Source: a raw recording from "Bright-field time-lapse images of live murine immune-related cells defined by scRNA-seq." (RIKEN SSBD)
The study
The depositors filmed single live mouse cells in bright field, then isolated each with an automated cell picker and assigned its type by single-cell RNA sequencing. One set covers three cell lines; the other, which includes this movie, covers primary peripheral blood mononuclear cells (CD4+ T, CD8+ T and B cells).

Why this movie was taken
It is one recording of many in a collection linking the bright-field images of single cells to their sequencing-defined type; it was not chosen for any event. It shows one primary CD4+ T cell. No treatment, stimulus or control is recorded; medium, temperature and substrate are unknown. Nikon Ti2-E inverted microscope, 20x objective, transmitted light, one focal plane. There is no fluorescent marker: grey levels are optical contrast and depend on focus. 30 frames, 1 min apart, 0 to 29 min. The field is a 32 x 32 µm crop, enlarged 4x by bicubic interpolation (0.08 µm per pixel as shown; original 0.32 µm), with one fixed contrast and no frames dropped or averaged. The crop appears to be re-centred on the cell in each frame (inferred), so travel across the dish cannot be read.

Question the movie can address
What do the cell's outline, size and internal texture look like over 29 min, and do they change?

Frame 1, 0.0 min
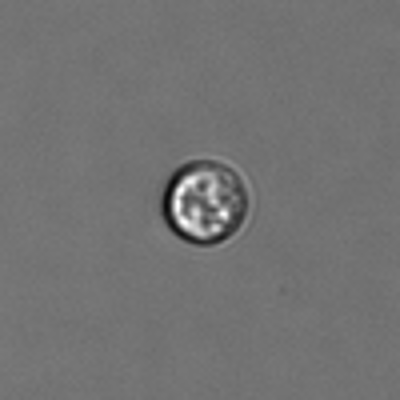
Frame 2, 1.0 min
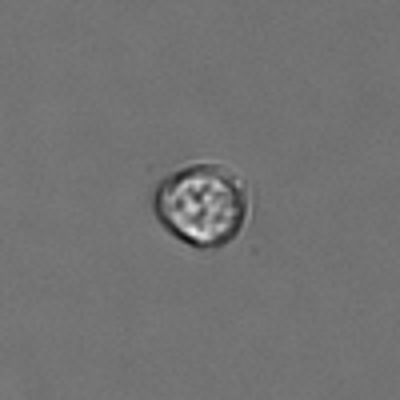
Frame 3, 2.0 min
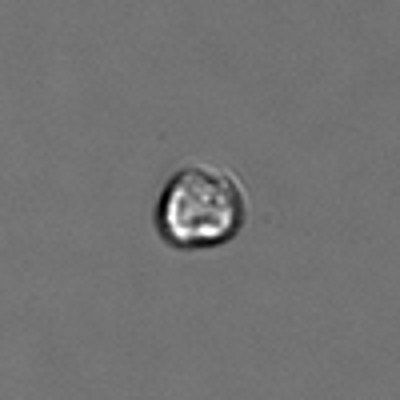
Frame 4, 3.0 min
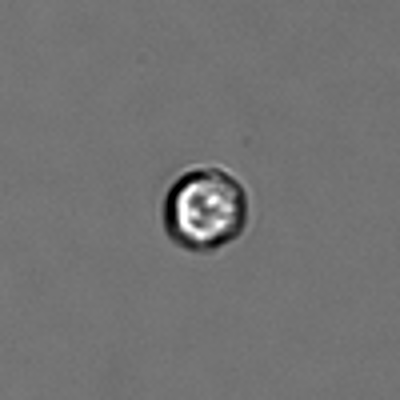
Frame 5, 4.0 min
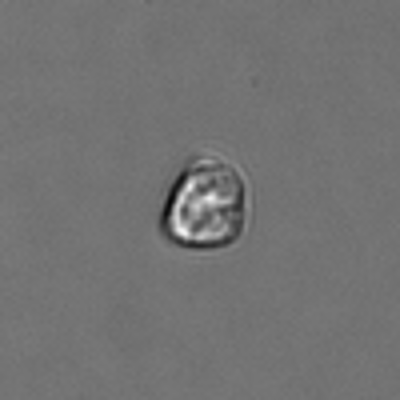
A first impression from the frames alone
Background specks slide past the cell in one direction, so relative travel may be readable after all. My notes said travel cannot be read, and I passed over these specks as debris. In frames 1-6 one speck shifts from below the cell to well above it, about 22 µm in 5 min (steps of roughly 2.5-6 µm per min). In frames 2-4 a second speck keeps the same offset from the first, to within a few tenths of a micrometre. In frames 13-16 another speck, or the same one seen again, makes steps of roughly 7-8.5 µm per min in the same direction. A fixed offset fits marks on the dish or optics better than freely diffusing debris. If the crop follows the cell, the cell is therefore moving toward the lower side of the frame relative to those marks, at about 4-8 µm per min. This could be crawling, rolling, flow or stage drift. Marks on the camera would not separate cell motion from stage motion. The distances are read by eye.

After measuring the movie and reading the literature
Hidden background pattern reveals a T cell's drift
Although the movie was cropped to keep the cell centred, faint background marks let its path be rebuilt: the T cell moved about 190 µm almost straight in 29 minutes relative to those marks, more likely carried along than crawling, though the cause was not tested directly.

Not testable here: the uncropped field was unavailable, and the main movie contains no neighbour, so what moved the cell is inferred.

A cell-centred crop should hide how far a cell travels. The first reader saw faint specks slide past this CD4+ T cell and suggested that its travel was still readable. This holds. With the cell masked, the whole background matches at a single displacement in 29 of 29 consecutive frame pairs, well above 60 unrelated pairs. The specks follow it to about a pixel; those of frames 1-6 and 13-16 are different marks. The summed path is 191 µm down the image and 11 µm sideways, 6.8 µm/min, all 29 steps in one sense. The path can be rebuilt in 6 of 6 movies.

The sliding is produced by the crop following the cell; the recovered path is the crop's. The marks most likely belong to camera or optics: shifts are whole original pixels, and two movies labelled plate 6 and plate 7 share a background although the other cell is absent in 23 of 23 frames where it should appear. Only that 1 of 15 movie pairs matched, and main matched none, so for main this is by analogy. Stage motion would leave the same trace and is not excluded for the main movie.

Passive carriage is favoured. Four of four travelling cells head within 18 degrees of the same image direction, and two of six stay put. In plate5_7 one neighbour moves the same way past a stationary B cell, which excludes stage drift there. The main cell's sideways steps are uncorrelated, with a diffusion coefficient about a quarter of the free thermal value, as near a floor.

Against this, motion along the travel axis is persistent beyond a steady drift, so the flow varies or the cell contributes. Two supports failed on checking: internal texture changes as fast in a stationary cell, so tumbling is not shown, and the faint rim is asymmetric in two directions, so it says nothing about front or rear. A related study used a PrimeSurface dish, known as low-attachment (a check plus background knowledge), but this movie's dish is unknown. One CD8+ cell looks active on top of the common motion.

Background-based alignment is known (PMC11355451). What is left as new is modest: these deposited crops carry their own paths, and a raw path should not be read as migration. The probable source paper could not be read.

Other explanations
Stage drift in the main movie (about 13%): optics-fixed marks cannot separate it from cell motion. Against, indirectly: plate5_7 has a still and a moving cell in one field; both plate5 cells and late plate6_1 hold still; loose-particle sideways jitter. These are other recordings, so it stays open.
Active crawling or swimming as main driver (about 10%): speed is in the lymphocyte range and y steps are persistent. Against: shared heading in 4 of 4; no speed-elongation link (rho -0.17 and -0.21, n=29, p above 0.25); the faint rim is larger on the upper, trailing side in 20 of 30 frames, but also larger right than left in 22 of 30, so optical asymmetry may explain it and this is neutral. In 1 movie (plate8_88, CD8+) sideways D 0.136 µm2/s with lag-1 correlation 0.42 and branched shapes suggest activity on top of +y motion.
Flow against tilt: not separated (remaining about 5%: other causes).
For the marks: dish-fixed (about 12%), which would make the path a true cell-to-dish path. Unrelated drifting debris: rejected, specks and texture move together.

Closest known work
Nearest opened: PMC11355451 (passages), alignment without fiducials to correct stage drift in multi-sample microscopy. Same: displacement from background image content. Differs: full fields and scene content; left as new is only the application, that cell-centred crops of this deposit still contain the crop path.
PMC6960549, PMC5795610 (abstracts only): fixed-pattern noise and registration in infrared cameras.
PMC9614430 (opened, passages): review naming lymphocytes among cells that can swim; cites Aoun 2020 (PMC7499394, not available). Relevant to the active rival only.
PMC8458560 (opened, passages): naive CD4+ T cells 13.2 µm/min in lymph nodes in vivo; different setting.
PMC11081631 (opened, passages): ALPS cell picking of other cells in a PrimeSurface dish with 3 ml PBS; whether this movie used that dish is unknown.
PMC11520405 (opened, passages): immune cells above 10 µm/min; no crop recovery.

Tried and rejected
Tumbling from texture change: withdrawn; median 1-min texture r is 0.46 main, 0.48, 0.43, 0.27 in the other travellers, but 0.45 in stationary plate5_7 and 0.95 only in plate5_65. Protrusions at the rear: neutral after measurement. Exact offset between plate6_1 and plate7_86: about 1 px slips, and only 179 of 240 direct frame pairs gave the match, so only the mosaic match is used. Speck fits under or beside the cell (B in frames 1-2, C in 14, D in 20) ignored. Fast plate8_88 fails at 3-min lag (6 of 27 pairs) because little background overlaps.
Processing as a cause: the re-centred whole-pixel crop creates the apparent sliding of the background; that is the effect measured. Bicubic enlargement was undone by 4x4 binning and checked by the sub-pixel control. Averaging or projection was not used (record). If the depositors divided or subtracted a reference image, its imprint would also be camera-fixed; this cannot be told apart and does not change the path.

